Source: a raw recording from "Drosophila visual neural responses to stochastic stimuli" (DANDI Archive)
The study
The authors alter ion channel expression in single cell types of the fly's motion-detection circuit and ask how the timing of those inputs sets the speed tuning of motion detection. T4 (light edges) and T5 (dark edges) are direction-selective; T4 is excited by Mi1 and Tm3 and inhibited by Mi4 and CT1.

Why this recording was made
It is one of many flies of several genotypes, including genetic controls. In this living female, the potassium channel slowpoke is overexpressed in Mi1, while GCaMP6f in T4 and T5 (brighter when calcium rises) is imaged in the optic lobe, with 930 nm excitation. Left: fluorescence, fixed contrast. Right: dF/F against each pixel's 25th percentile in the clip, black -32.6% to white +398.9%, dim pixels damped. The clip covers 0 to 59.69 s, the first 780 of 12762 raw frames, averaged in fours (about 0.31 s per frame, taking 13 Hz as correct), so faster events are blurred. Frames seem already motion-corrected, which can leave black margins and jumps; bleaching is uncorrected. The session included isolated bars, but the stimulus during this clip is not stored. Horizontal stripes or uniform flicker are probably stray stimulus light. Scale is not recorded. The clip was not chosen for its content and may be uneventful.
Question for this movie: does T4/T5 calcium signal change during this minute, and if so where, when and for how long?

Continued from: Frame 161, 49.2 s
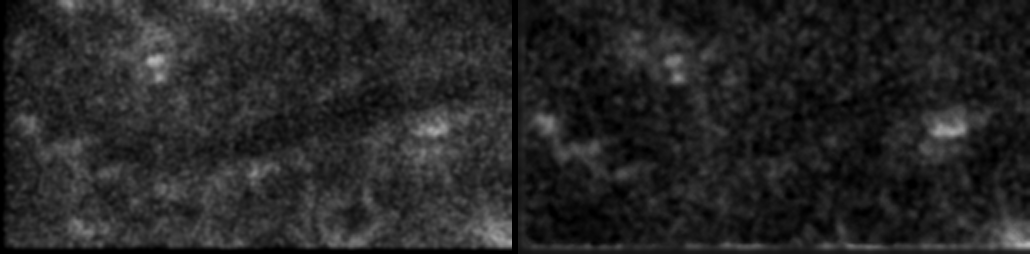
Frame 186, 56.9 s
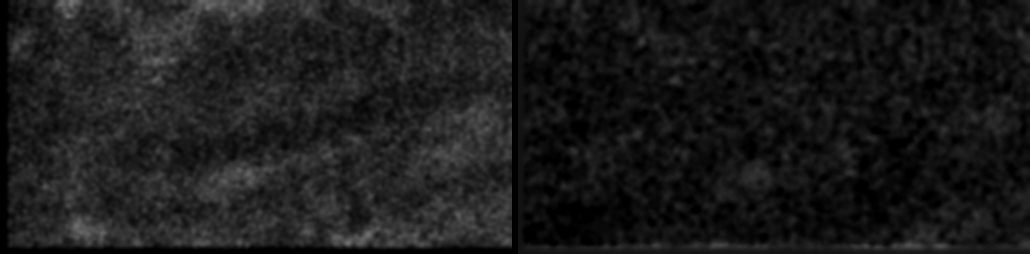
One local group of T4/T5 neurites at the starting end of the lower band shows the strongest long-lasting response so far. Active since 48.0 s, it spreads by 50.5 s into an oblique row along the dark strip and holds near 100% dF/F until 53.5 s. It then drops within about 0.6 s, returns more weakly around 54.8 s, is faint at 55.7 s and essentially gone by 56.9 s. During the sweeps, GCaMP6f signal fell within about a second, so a plateau of more than five seconds implies sustained or repeated input. The abrupt drop suggests drive was interrupted, although a focus shift could add to it. A persistent local light or dark stimulus, or spontaneous activity, could explain this; a passing bar would not. The changing outline suggests different neighbouring terminals contribute over time.

Neurites nearer the far end along the same band flicker weakly between about 50 and 53 s and are quiet by 54.5 s, too sparse for a fifth sweep. The pair of upper-band spots dwindles over the same seconds. By 56.9 s the tissue is near baseline.

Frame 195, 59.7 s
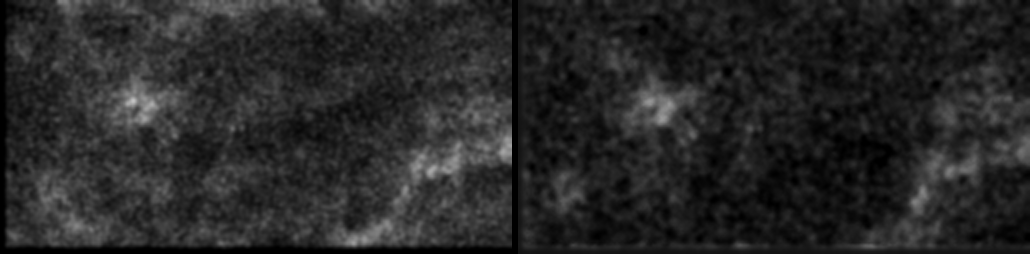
T4/T5 activity returns at several separate sites after only a short lull: calcium is still near baseline at 57.2 s, but by 57.8 s neurites at one end rise on both sides of the dark strip. The upper-band group opens into a ring with two hot spots by 58.8 s, perhaps terminals surrounding an unlabelled process, and collapses to haze by 59.1 s. A compact lower-band group peaks around 58.8-59.1 s and is nearly gone by 59.7 s, while an upper-band patch inward of the ring site rises from 59.4 s. At the opposite end, an edge group strong at 58.5-58.8 s is joined by an oblique row reaching inward and to the lower border.

The compact group, its partner across the strip and the edge group are the sites that opened the activity at 8.3-11 s, in a similar order. The same stimulus was therefore probably repeated about 49 s later. Activity at both ends at once does not fit a bar moving along the field, but one moving across it, or several local stimuli, could do this.

T4/T5 calcium therefore changes repeatedly this minute, in local events, four ordered sweeps, two each way, and a few responses lasting several seconds. Without stimulus timing and quantified controls, none can be attributed to Mi1 slowpoke.

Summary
T4 and T5 compare light or dark changes at neighbouring points of the eye and report motion. T4 is excited by Mi1 and Tm3 and inhibited by Mi4 and CT1. GCaMP6f shows calcium in their neurites, probably terminals arranged as a map of visual space.

Calcium was low until about 8 s, then rose in local patches (8.3-11.7 s). Four ordered sweeps followed, at about 11.7-14.8 s, 24.0-26.8 s, 32.6-35.4 s and 44.9-47.7 s. The first two ran one way along the tissue, the last two the other way. In each, successive neurite groups lit up and typically faded within about a second, as expected if columns were driven in turn. The lower band usually responded more strongly than the upper. Between sweeps, separate sites were active (notably 16-21 s), with lulls near 22, 29-32 and 38-44 s. One lower-band group stayed raised from 48.0 s to about 55 s. At 57.8-59.4 s several of the sites active at 8.3-11 s lit up again.

A moving bar or edge probably drove the sweeps. Three other flies, two of them genetic controls, show activity at the same clip times, with direction reversing between the second and third sweeps, so a spontaneous wave is unlikely.

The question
Yes: T4/T5 calcium changes repeatedly, mostly in the lower band and more weakly in the upper. Local responses usually last about 1-3 s per site; sweeps take about 2-3 s to cross the field. Longer responses of about 7 s occur at a few sites: an upright lower-band group (about 14-21 s) and, more strongly, the group at the starting end of the later sweeps (48.0-55 s, with a dip at 54.2 s). Sweeps are clearest at 12.9-13.5, 24.3-26.5, 33.8-35.1 and 45.5-47.4 s; the 0.0 s frame shows the weak early signal for comparison.

The movie answers where, when and how long clearly for strong events. Weak patches remain uncertain because small tissue or focus shifts could mimic them. Shared timing across flies points to the stimulus as cause, but what was shown is not stored. Controls sweep at similar times, so any effect of Mi1 slowpoke would need logged stimuli and many flies.

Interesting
1. The first two sweeps ran along the outer part of the lower band (12.9, 25.2 s). The later two ran the opposite way, beside the dark strip (33.8, 45.8 s). These could be two sublayers with opposite preferred directions, as in lobula plate layers 1 and 2 [PMC5582866]. Confidence: high for the pattern, moderate for the reading, with two sweeps each way. Test: repeat bars in both directions with a layer marker and map direction tuning per pixel.

2. A tiny upper-band process was active from about 36 s, faded near 40 s and was strong again at 44-46.5 s, while its neighbours rested. It may be one varicosity with its own sustained input; the spot pair seen after 47 s is a different site. Confidence: moderate that calcium rose, low on the cause; focus drift could contribute. Test: sparse labelling, a calcium-insensitive reference and volume imaging.

3. As the third sweep ended and after the fourth, lower-band neurites at the starting end rose again (34.5-34.8 s; 48.0-55 s). This could be an offset response, a returning stimulus or persistent activity. Confidence: high that calcium rose, low on the cause. Test: logged single sweeps with long gaps and darkness trials, with T4 and T5 labelled separately, in slowpoke and control flies.

